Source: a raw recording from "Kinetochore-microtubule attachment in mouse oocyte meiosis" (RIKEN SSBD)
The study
The authors ask how the stability of kinetochore-microtubule attachments is regulated in space and time during meiosis I in mouse oocytes, including the roles of Aurora B/C kinases, phosphatase recruitment to kinetochores and stretching of bivalents (paired homologous chromosomes).

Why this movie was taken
It is one recording of a set following kinetochores and chromosomes in live oocytes around Aurora B/C inhibition. The archive says AZD1152, an Aurora B/C inhibitor, was added 3 h after nuclear envelope breakdown. The frame of addition and the stage at the first frame are not recorded. The file name contains "AZD", but the set may include untreated controls. It is one of two recordings in the session, probably consecutive parts. Left: confocal maximum projection of 17 planes 1.5 µm apart; green, mEGFP-CENP-C (kinetochores); magenta, H2B-mCherry (chromosomes). Right: transmitted light, middle plane. 150 frames, about 5.14 min apart, 0 to 766.5 min; three are missing (black). Field 30 µm, 0.119 µm per pixel. Projection hides depth; images are smoothed, contrast is fixed per channel and bleaching is uncorrected. Whole-field jumps are probably stage re-centring. Microtubules are not labelled.

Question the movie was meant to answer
How do the positions and arrangement of kinetochores and chromosomes change over time in an oocyte recorded for the Aurora B/C inhibitor experiment?

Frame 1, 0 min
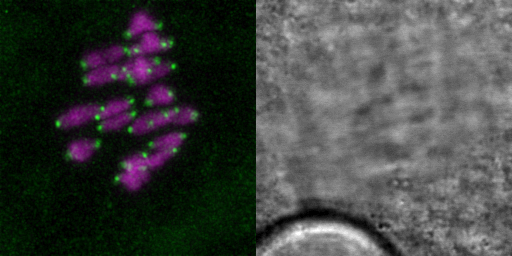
This is a mouse oocyte in meiosis I, with its homologous chromosomes paired as 20 bivalents held together by crossovers and arm cohesion. H2B-mCherry marks the chromatin. mEGFP-CENP-C marks the inner kinetochores, and the two sister kinetochores of each homolog normally act as one unit, so each bivalent has a kinetochore pole at either end. The spindle must attach these ends to opposite poles before separase releases the homologs. In other work, Aurora B/C destabilises incorrect attachments by phosphorylating outer-kinetochore proteins, while phosphatases oppose it. Tension stretches the bivalent and moves kinetochores away from the kinase concentrated along the chromosomes. Inhibiting the kinase with AZD1152 tests whether attachments and chromosome positions still need this activity.

The oocyte is probably in prometaphase I, with biorientation largely in place but alignment unfinished. Most bivalents are elongated and nearly parallel, with CENP-C at their opposite ends, which implies pulling along a shared spindle axis. Yet they are staggered along that axis, forming a broad band rather than a tight plate. The organelle-poor, faintly streaked cytoplasm around them fits an unlabelled spindle. Some bivalents look short or round, perhaps because they are small, tilted in depth or less stretched. Whether the inhibitor is already present cannot be told from this frame.

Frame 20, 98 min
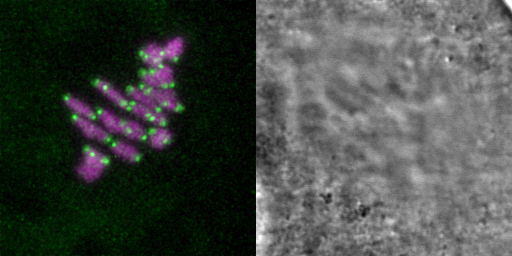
The oocyte keeps its bivalents under tension but neither packs them into a tight plate nor enters anaphase. At each moment the resolvable bivalents stay elongated and parallel, with CENP-C at opposite ends, so attachments to both poles are probably holding and cohesion is intact. Their arrangement is not frozen: the stagger along the spindle axis changes, and one bivalent well outside the group at 15 min has probably joined its edge by 31 min. Outer bivalents often point their arms away from the group with both kinetochores facing it, as if microtubules hold the kinetochores while the arms are excluded from the spindle.

The shared axis turns by roughly 50°, mostly after 51 min. The large round body, perhaps an injected oil droplet, shifts around the chromosomes in the same sense, so the whole oocyte may be rolling rather than the spindle turning alone. Persistent stagger could reflect Aurora B/C inhibition or slow normal congression; this interval cannot separate them.

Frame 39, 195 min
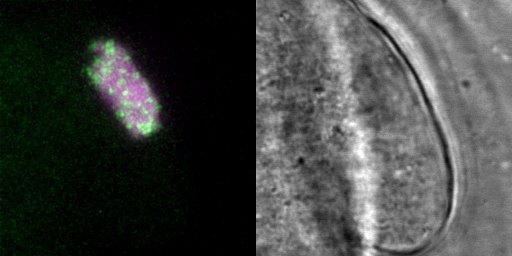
The oocyte has entered anaphase I, but it does not separate its homologs cleanly, and its attempt at division is not closing. From 113 to 149 min most bivalents pack closer into a ragged plate, while one lies about 8-12 µm off it, both kinetochores displaced to one side. By 154 min this stray bivalent is stretched, with CENP-C at opposite tips and parallel to the others, so it was probably pulled from both poles late, without reaching the plate. Anaphase begins by about 159 min. By 165 min chromatin extends about 23 µm along the spindle axis, with CENP-C at both ends, chromatin trailing between them and a few isolated chromosomes. Separase has therefore probably released at least some homologs. The spindle checkpoint tolerates rare misaligned bivalents in normal mouse oocytes [PMC3898714], so this alone does not show that drug is present.

The cortex deforms from about 159 min, and by 175 min a broad lobe is partly partitioned off. Its boundary crosses the waist of a 20 µm chromatin dumbbell, so one homolog set overlaps the lobe while the other still lies in the oocyte, joined by lagging chromatin. By 180 min the dumbbell has shortened to about 13.5 µm with CENP-C still spread to both ends, and no second mass is left behind. Both sets have therefore probably recoiled together beneath the lobe, whose base widens by 195 min instead of pinching shut.

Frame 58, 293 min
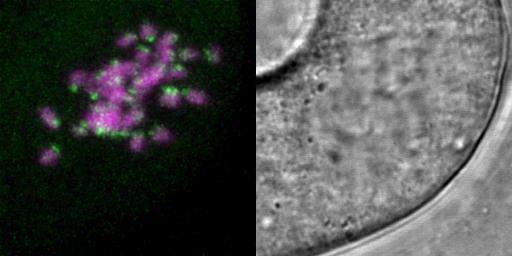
The oocyte has failed to divide and is now setting its chromosomes free again, probably in a meiosis II-like state. The partition is gone by 211 min, and the remaining bulge flattens into a smoothly rounded outline by 247 min, so the cleavage attempt regressed. The chromatin meanwhile shortens from about 13 to 9.5 µm. At 226-247 min its CENP-C is concentrated toward both ends, as expected if both homolog sets recoiled into one mass.

From 262 min the mass loosens. Single chromosomes leave it first: by 272-283 min a few sit on opposite sides of the mass, spanning about 25 µm, with their kinetochores turned back toward it, perhaps because microtubules hold these while pushing the arms outward. By 293 min the mass itself is breaking up. Many isolated chromosomes are short, with CENP-C at one end, as expected for homologs whose two sisters are still joined. No spindle is labelled.

In other work, mouse oocytes with Aurora B/C blocked, including by AZD1152, begin to extrude a polar body, fail cytokinesis and retract it [PMC3937256]. The same sequence here makes drug exposure more likely without proving it. Mechanical or light damage could also stop division.

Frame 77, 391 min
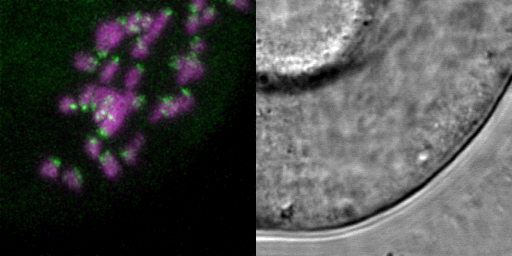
The oocyte stays in an M-phase-like state but does not build a metaphase II plate. Its chromosomes remain condensed, with no sign of nuclei, and the scatter widens from about 23 µm to at least 30 µm, with some now at or beyond the field edge. The central mass loosens and regroups into changing clusters, leaving more chromosomes alone by 391 min.

Many isolated chromosomes still carry CENP-C toward one end, so sisters probably remain joined. I count roughly 25 bodies, including unresolved clusters. That exceeds the 20 expected from one homolog set and supports retention of both after failed division, although projection makes the count uncertain.

Several outliers keep their kinetochores facing the group, but others point elsewhere, so no common axis is evident. This fits a disorganised spindle or one-sided attachments that go uncorrected when Aurora B/C is inhibited; the doubled chromosome load could also hinder alignment. Without labelled microtubules, these cannot be separated.

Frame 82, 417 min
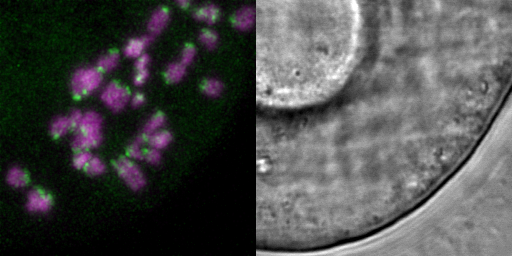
The oocyte keeps its chromosomes condensed and mobile, but still gathers them onto no common plate. The central mass breaks up, mostly after 406 min, leaving strings and small groups with clear gaps between them, so its chromosomes were probably clustered rather than permanently fused.

Two movements look directed, and they follow the same route. A first chromosome at the group's edge closes on the outlying pair from about 8 to 3 µm between 396 and 406 min and overlaps it by 412 min. A second then closes from about 12 to 4 µm between 401 and 417 min, roughly 0.5 µm/min. The first carries CENP-C on its leading side at 396-401 min and the second at 401-412 min, which fits microtubules pulling them by their kinetochores, perhaps toward a local spindle pole; cytoplasmic flow remains possible. By 417 min the two outlying bodies, together probably about four chromosomes, both have kinetochores facing the group.

A few longer bodies carry CENP-C at both ends. These could be unseparated bivalents or neighbours lying end to end. If bivalents persist, the body count is weaker evidence that both separated homolog sets remain.

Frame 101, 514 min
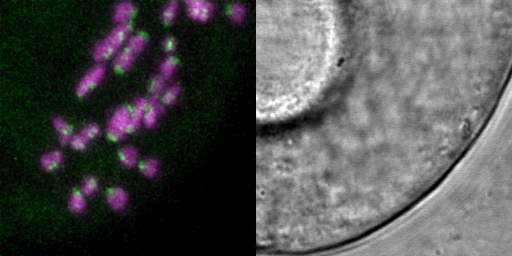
The oocyte remains condensed and M-phase-like, and its chromosomes take up a shared axis that lasts, although they still form no plate. From about 473 to 514 min most elongated, isolated bodies tilt the same way in every frame, along the length of the scattered group, and by 509-514 min several 4-6 µm bodies lie almost parallel. One large body about 5 µm long, probably the same one throughout, lies along this axis and repeatedly shows CENP-C at opposite tips between 458 and 514 min. This fits a bivalent, or linked chromosomes, pulled from both ends within a bipolar microtubule array. Crowding into the elongated cytoplasm between the droplet and the cortex could also align them.

Small bodies about 2-3 µm long accumulate at the end where only two outlying bodies sat at 417 min; about ten lie there by 499 min, many with CENP-C biased to one side, as expected for homologs with joined sisters.

About 26 bodies are resolvable at 499 min, with roughly 70 CENP-C spots. One homolog set would give 20 bodies and at most 40 spots even if every sister pair had split, so both sets were probably retained. The cortex stays smooth, without a new cleavage attempt.

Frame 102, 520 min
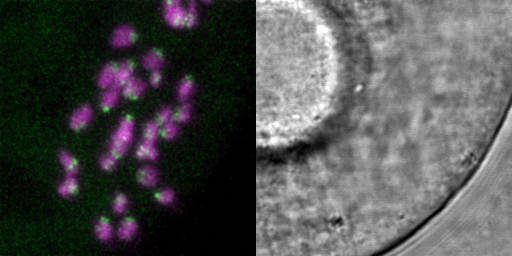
The oocyte stays condensed, and part of the aligned group loses its parallel arrangement over one 5-min interval while the shared axis itself persists. Where two long parallel bodies lay, about four shorter ones now touch, and a third nearby body looks shorter. At least two of the four carry CENP-C at the end facing away from their neighbours. Some of the "long bivalents" were therefore probably homologs lying end to end or loosely linked, whose link loosened or which swung apart. Bivalents tilting in depth could look similar in projection.

Most of the remaining elongated bodies still tilt along the former axis, so a bipolar array, or the elongated cytoplasm they occupy, may still be ordering them. One elongated chromatin body in the middle lies along it with CENP-C at its tip and near its other end, so pulling from both sides remains possible there; a small chromosome now abuts its lower end. The outermost small chromosomes largely keep their relative arrangement as the whole field shifts, so the rearrangement is local. No plate forms and no anaphase begins.

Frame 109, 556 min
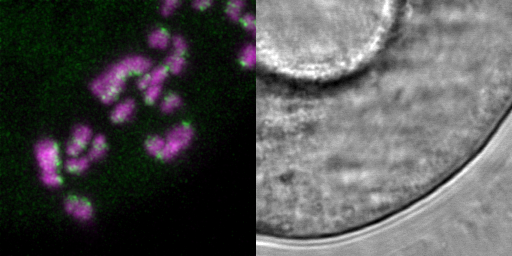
The oocyte stays condensed, and its chromosomes now regroup with kinetochores turned the same way, without forming one plate. The shared axis weakens at 525 min. At 535 min about 28 bodies are resolvable, mostly small with a clumped centre. By 550 min many lie in a curved string, and by 556 min part of it is a compact band about 8 µm long with CENP-C lined up along its inner edge. A second, shorter block carries CENP-C on the side facing the group. This shared polarity suggests that microtubules hold each set's kinetochores from one side while the arms point outward, perhaps around local poles; chance packing is possible.

One long body keeps CENP-C at both ends from 530 to 556 min, although neighbours touch it in several frames, so a bivalent or end-linked pair pulled both ways remains possible. The group's axis turns as the droplet shifts, so the oocyte may be rolling again. No anaphase or cleavage begins.

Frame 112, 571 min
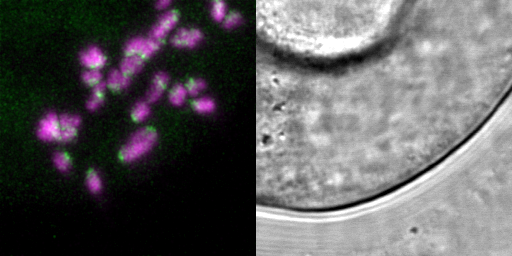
The oocyte stays condensed and M-phase-like, and the kinetochore-aligned sets seen at 556 min prove temporary. The curved band bunches up by 561 min, then opens by 566-571 min into a chain with CENP-C at several places along it. The smaller block keeps its kinetochores toward the group at 561 min, then separates into at least two bodies by 566 min. If local poles held these sets, their hold was therefore short-lived or the poles themselves reorganised.

One large body behaves differently. It loses the small neighbour at its lower end by 561 min yet stays about 5-6 µm long, with CENP-C at opposite tips through 571 min. This persistence strengthens the case for a bivalent or firmly linked pair pulled both ways, because loosely touching homologs should swing apart.

The two nearby outermost small chromosomes keep their kinetochores toward the group, which fits one-sided attachment. No plate, anaphase or cleavage follows.

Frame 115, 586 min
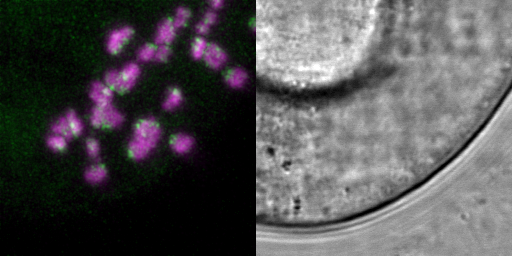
The oocyte stays condensed and M-phase-like, still moving individual chromosomes without assembling a plate. The clearest movement is probably one small chromosome on the outer side of the group. Between 571 and 576 min it closes from about 9 to 4.5 µm, centre to centre, on the long body, then remains beside it at 586 min with CENP-C facing it. A kinetochore-led approach near 0.9 µm/min fits microtubule pulling, after which the chromosome is held one-sidedly instead of becoming bioriented. Flow, or a mistaken identity across the 5-min gap, is possible.

The long body keeps CENP-C at opposite tips at 576 min, but by 586 min it is broader and its upper end carries several CENP-C spots. The small neighbour touching that end at 576 min has probably overlapped or joined it, so the body no longer tests cleanly for a bivalent pulled both ways.

Elsewhere, the central chain breaks into separate bodies and then forms a looser curved string, so contacts among these chromosomes remain reversible.

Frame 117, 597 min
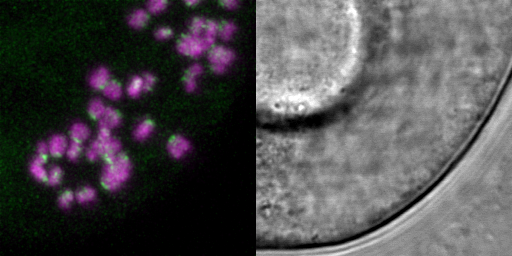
The oocyte stays condensed and now draws its chromosomes into two loose groups, still with no metaphase II plate. At 592 min they lie in a straggling chain, but by 597 min one end has opened into an incomplete ring about 10 µm across around a chromatin-free space. Along the crescent farthest from the long body, CENP-C mostly faces this space, and the two small chromosomes closing the bottom also carry some on that side. This resembles a rosette around a local microtubule focus, although chance packing or projection could also produce it, and earlier arrangements lasted only minutes.

The other group tightens from an open cluster at 592 min into a compact one, with no clear kinetochore orientation.

The outer chromosome that had approached the long body is still about 5 µm from it at 592 min but about 8 µm away by 597 min, so any hold there lasted only about 15 min. Its CENP-C still faces the group, consistent with one-sided attachment elsewhere. The long body now abuts the central chain, leaving its own kinetochores harder to assign.

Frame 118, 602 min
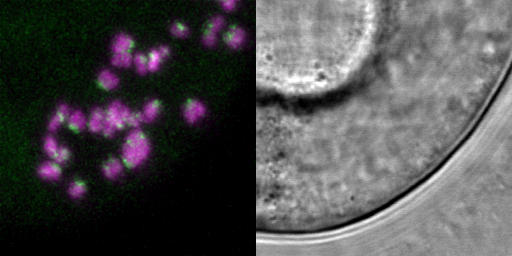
The oocyte stays condensed, and the ring-like group outlasts one 5-min interval, though it is being rearranged. A chromatin-free space still lies inside a broken circle about 9-10 µm across. Several chromosomes around it keep CENP-C on the inner side, which modestly favours a local microtubule focus over chance packing. The ring is loosening, however: the two small chromosomes at its open end part from about 2.3 to 5 µm, one staying near the long body.

The central chain breaks, leaving one chromosome alone with its CENP-C still toward the ring, so contacts remain reversible. The long body is again largely clear of the chain, with CENP-C near both ends. That revives the case for a bivalent or firmly linked pair, although extra spots at its upper end could belong to an overlapping chromosome.

The outer chromosome stays about 8 µm from the long body, its kinetochore still toward the group. Most of the other compact group is no longer visible, probably because the whole-field shift carried it out of view, so whether it dispersed is unknown.

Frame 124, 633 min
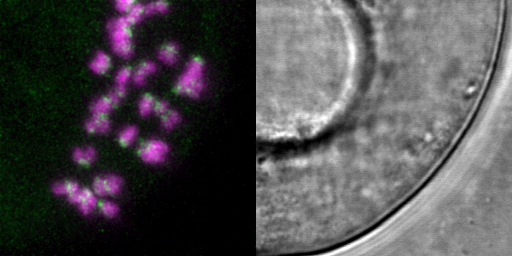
The oocyte stays condensed and M-phase-like, and again its chromosomes briefly share an axis without forming a plate. The ring opens by 607 min and its outer arc breaks into strings, so any microtubule focus there was short-lived. By 612-617 min the long body stands clear, about 4.5-5 µm long with CENP-C at opposite tips, and several smaller chromosomes beside it lie roughly parallel. This favours a bivalent or linked pair pulled both ways, perhaps within a transient bipolar array, but by 622 min neighbours overlap it and the alignment is lost.

The outer chromosome closes on the long body from about 8 to 5 µm between 612 and 622 min, and probably touches it by 628 min. The wedge-shaped body at 633 min may contain both.

The compact group re-enters view, so it had only left the field. At 633 min another tight cluster of about four chromosomes has much of its CENP-C turned inward, consistent with a new local focus or chance packing. Neither anaphase nor cleavage follows.

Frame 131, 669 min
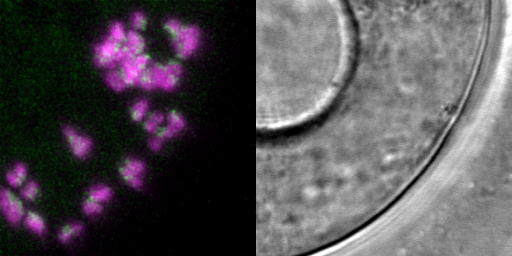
The oocyte stays condensed and again pulls chromosomes into a dense local cluster, while others spread into a loose arc instead of joining a plate. At 643-648 min the upper group is clumped. By 658 min it holds several elongated, roughly parallel bodies with gaps between them, but by 669 min these have packed into a mass about 10 µm across. With the long body nearby, this mass partly encloses a chromatin-free space, and some CENP-C lies on its inner edge. That again suggests a transient microtubule focus, though projection or chance packing could produce it.

The long body carries CENP-C at opposite tips at 643 min, but mostly along the side facing the group by 658 min. This weakens the earlier case for a stable bivalent pulled both ways: both kinetochores may now be held from one side, or an overlapping homolog may confuse the pattern.

Toward the other end, small clusters split and regroup within minutes, so contacts remain reversible. No anaphase or cleavage begins.

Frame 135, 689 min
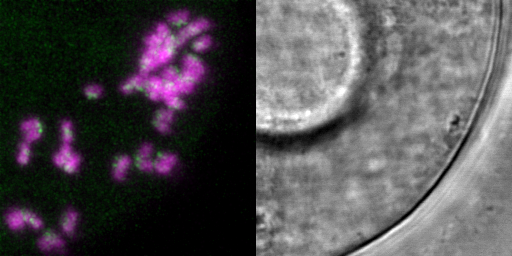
The oocyte stays condensed and M-phase-like, and its dense upper cluster now outlasts the earlier local groupings. About 10 µm across, it persists for 20 min while chromosomes within it rearrange. The chromatin-free space inside narrows to a slit by 689 min, with some CENP-C still along its edges at 674, 684 and 689 min. That modestly strengthens the case for a microtubule focus holding kinetochores inward, although projection could also line them up. The long body can no longer be followed reliably in this mass.

The cluster still exchanges chromosomes with its surroundings. Of two small ones about 3 µm from it at 684 min, one has probably joined its edge by 689 min. The other stays roughly 4 µm away with CENP-C facing away from the cluster, as if held from elsewhere. A string trailing from the cluster at 684 min breaks by 689 min, leaving one body near the cluster and others farther off.

The remaining chromosomes keep regrouping in pairs and threes. No plate, anaphase or cleavage follows.

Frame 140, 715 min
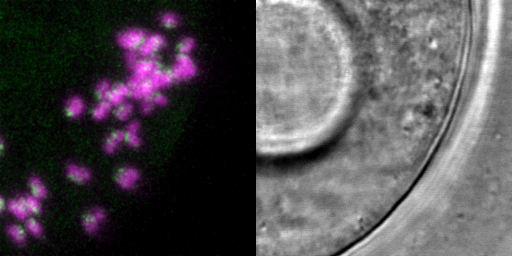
The oocyte stays condensed and M-phase-like, and its dense upper cluster now loosens from within instead of maturing into a plate. At 694 min the cluster still holds elongated, nearly parallel bodies either side of a slit, but by 700 min they have closed over it. This weakens my earlier case for a microtubule focus inside: the slit may simply have been a gap between bodies. By 705 min chromosomes begin spreading from the mass, and by 715 min it is a branched chain with four or five distinct small chromosomes at its lower edge. Contacts within even this longer-lived cluster therefore remain reversible.

Just below, a small set of two or three chromosomes keeps much of its CENP-C toward their shared junction from 700 to 715 min, consistent with a small local focus or kinetochores simply touching. Isolated chromosomes point differently: one faces the cluster at 700-705 min, while the one beside it at 715 min faces away, so no common axis emerges. Neither anaphase nor cleavage begins.

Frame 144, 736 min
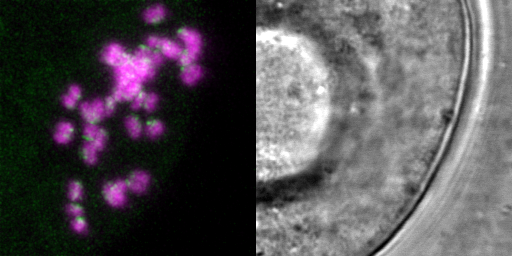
The oocyte stays condensed and M-phase-like, and now draws in outlying chromosomes without building a plate. The clearest is probably one lone chromosome, which closes from about 18 to 10 µm on the dense upper cluster between 720 and 736 min, near 0.5 µm/min. Part of this approach is collective: between 720 and 725 min the lower chromosomes close just as fast, from about 18 to 15 µm, as if flow or a shared pull moved them all. From 725 to 736 min the lone chromosome goes on from about 15 to 10 µm while the lower group stays near 14 µm, so it then moves independently. Its CENP-C stays on the side facing the rest of the group throughout and on the leading side from 725 min, which supports kinetochore-led microtubule pulling, though local flow remains possible.

A body beside the cluster bends into a crescent about 3.5 µm long by 730 min, with CENP-C at both tips facing the cluster. Both ends may be pulled toward one side, as in an uncorrected attachment of a bivalent or linked pair. By 736 min neighbours touch it, so its identity is less clear.

The cluster's core persists despite the loosening at 715 min, while small groups below keep exchanging partners. Neither anaphase nor cleavage begins.

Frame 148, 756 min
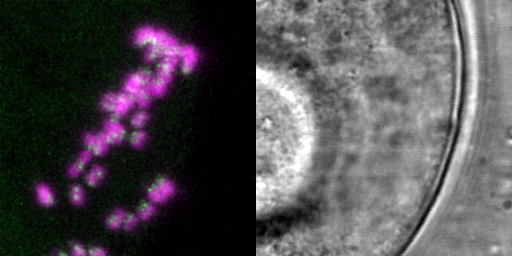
The oocyte stays condensed and M-phase-like, and now stretches its dense upper cluster into a chain instead of compacting it into a plate. The broad core at 746 min narrows by 756 min into an uneven line roughly 20 µm long. CENP-C is scattered along it without clear opposed pairs across it, so it does not look like a bioriented plate; chromosomes may be strung along a microtubule bundle, or merely lie end to end in projection.

At its upper end, a crescent carries CENP-C on its concave side at 746 min, closes into a small loop lined with CENP-C at 751 min, then opens into a hook. Several small chromosomes beside the loop have probably joined this hook. Kinetochores stay largely inward through these shape changes, which favours a shared microtubule focus over chance packing.

The lower chromosomes spread out by 746 min, form an arc by 751 min and break into strings, so contacts there remain reversible. Neither anaphase nor cleavage begins.

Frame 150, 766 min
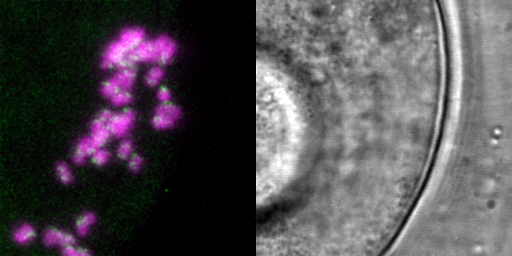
The oocyte is still condensed and M-phase-like at the end of the recording, and it breaks up the chain instead of turning it into a plate. By 761 min the hook has opened into a bar with much of its CENP-C on the underside, toward the other chromosomes. By 766 min the bar has packed into a thicker cap and the chain below has split into two main clusters. The cap's inward kinetochores again suggest a shared microtubule focus, while the broken chain weakens my idea of one bundle stringing it together.

A large chromatin body, probably the same one throughout, closes on the cap from about 16 to 8 µm, near 0.8 µm/min, while the lower lone chromosome moves away. This excludes a stage shift and fits microtubule pulling. Some of its CENP-C leads, but some lies elsewhere, so flow remains possible.

No second anaphase, cleavage or nuclei appeared after the failed division. Persistent disorder fits uncorrected attachments under Aurora B/C inhibition, but cannot prove drug exposure.

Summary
In this mouse meiosis I oocyte, microtubules (unlabelled) should pull the two kinetochore ends of each bivalent to opposite poles until cohesin cleavage frees the homologs. From 0 to 98 min many bivalents are elongated and parallel with CENP-C at both ends, implying tension, but they stay staggered. They pack into a ragged plate by 113-149 min, one bivalent remaining off it; this one is stretched between opposed kinetochores by 154 min. Anaphase begins by about 159 min, and chromatin stretches along the axis with lagging material. The cortex deforms from about 159 min and a lobe is partly partitioned by 175 min, its boundary crossing a 20 µm chromatin dumbbell. By 180 min the dumbbell recoils to about 13.5 µm, and the partition is gone by 211 min, so cytokinesis failed and both homolog sets probably recoiled into one mass. That mass loosens from 262 min. Until 766 min chromosomes stay condensed and mobile, gathering into strings, arcs and clusters that usually last minutes. Neither a stable plate nor a second anaphase appears. Many small bodies carry CENP-C on one side, as expected for homologs with joined sisters.

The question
Partly answered. The arrangement changes from staggered, axially stretched bivalents (0-98 min), through a ragged plate (113-149 min) and abnormal anaphase (159-175 min), to one mass (180-257 min), then scattered chromosomes (by 293 min onward). Kinetochores change from opposed ends on a shared axis (0 min) to mixed orientations. A shared axis of elongated bodies returns for about 45 min (473-520 min) without a plate, and inward-facing sets appear briefly (556, 597 and 766 min). The movie does not show whether Aurora B/C inhibition caused this: drug exposure is unconfirmed and microtubules are unlabelled. One companion oocyte from the session also recoils its anaphase chromatin and then scatters chromosomes, while another separates two homolog groups, extrudes a polar body and forms a compact plate, so the failure is not universal; their treatments are not recorded. In other work, Aurora B/C-blocked oocytes begin to extrude and then retract the polar body [PMC3937256], which fits, but light damage, injection damage or the doubled chromosome load could contribute. Projection and chromosomes leaving the field limit tracking and counting.

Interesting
1. Chromosomes sometimes travel with CENP-C leading: two in succession toward the same outlying pair (396-417 min, about 0.5 µm/min) and one toward the dense cluster (725-736 min, after a partly collective approach). Others cluster with kinetochores inward (597-602, 751-766 min). Short-lived local microtubule foci could explain both. Confidence is moderate for pulling, low for foci. Image microtubules and pole proteins in 3D at intervals below one minute, then depolymerise microtubules.

2. About 25-28 bodies are resolvable at 391, 499 and 535 min, and roughly 50-80 CENP-C spots in frames sampled from 304 to 664 min, against 33-44 before division counted the same way. One homolog set has 20 bodies and at most 40 sister kinetochores even if all sisters split, so both sets probably remained after the cleavage attempt regressed. Confidence is moderate to high, because projection and noise affect the counts. Count chromosomes and kinetochores in chromosome spreads, with chromosome-specific FISH.

3. One long body, probably the same one, repeatedly shows CENP-C at opposite tips from 458 to 576 min and lies along the axis shared by other elongated bodies at 473-520 min. It may be a bivalent that escaped separation or two linked homologs pulled both ways; crowding between the droplet and cortex could also align bodies. Confidence is moderate for the shared axis, low for the body's identity, because neighbours repeatedly overlap it. Photo-label single bivalents before anaphase, stain arm cohesin (REC8), identify homologs by FISH and image the spindle.

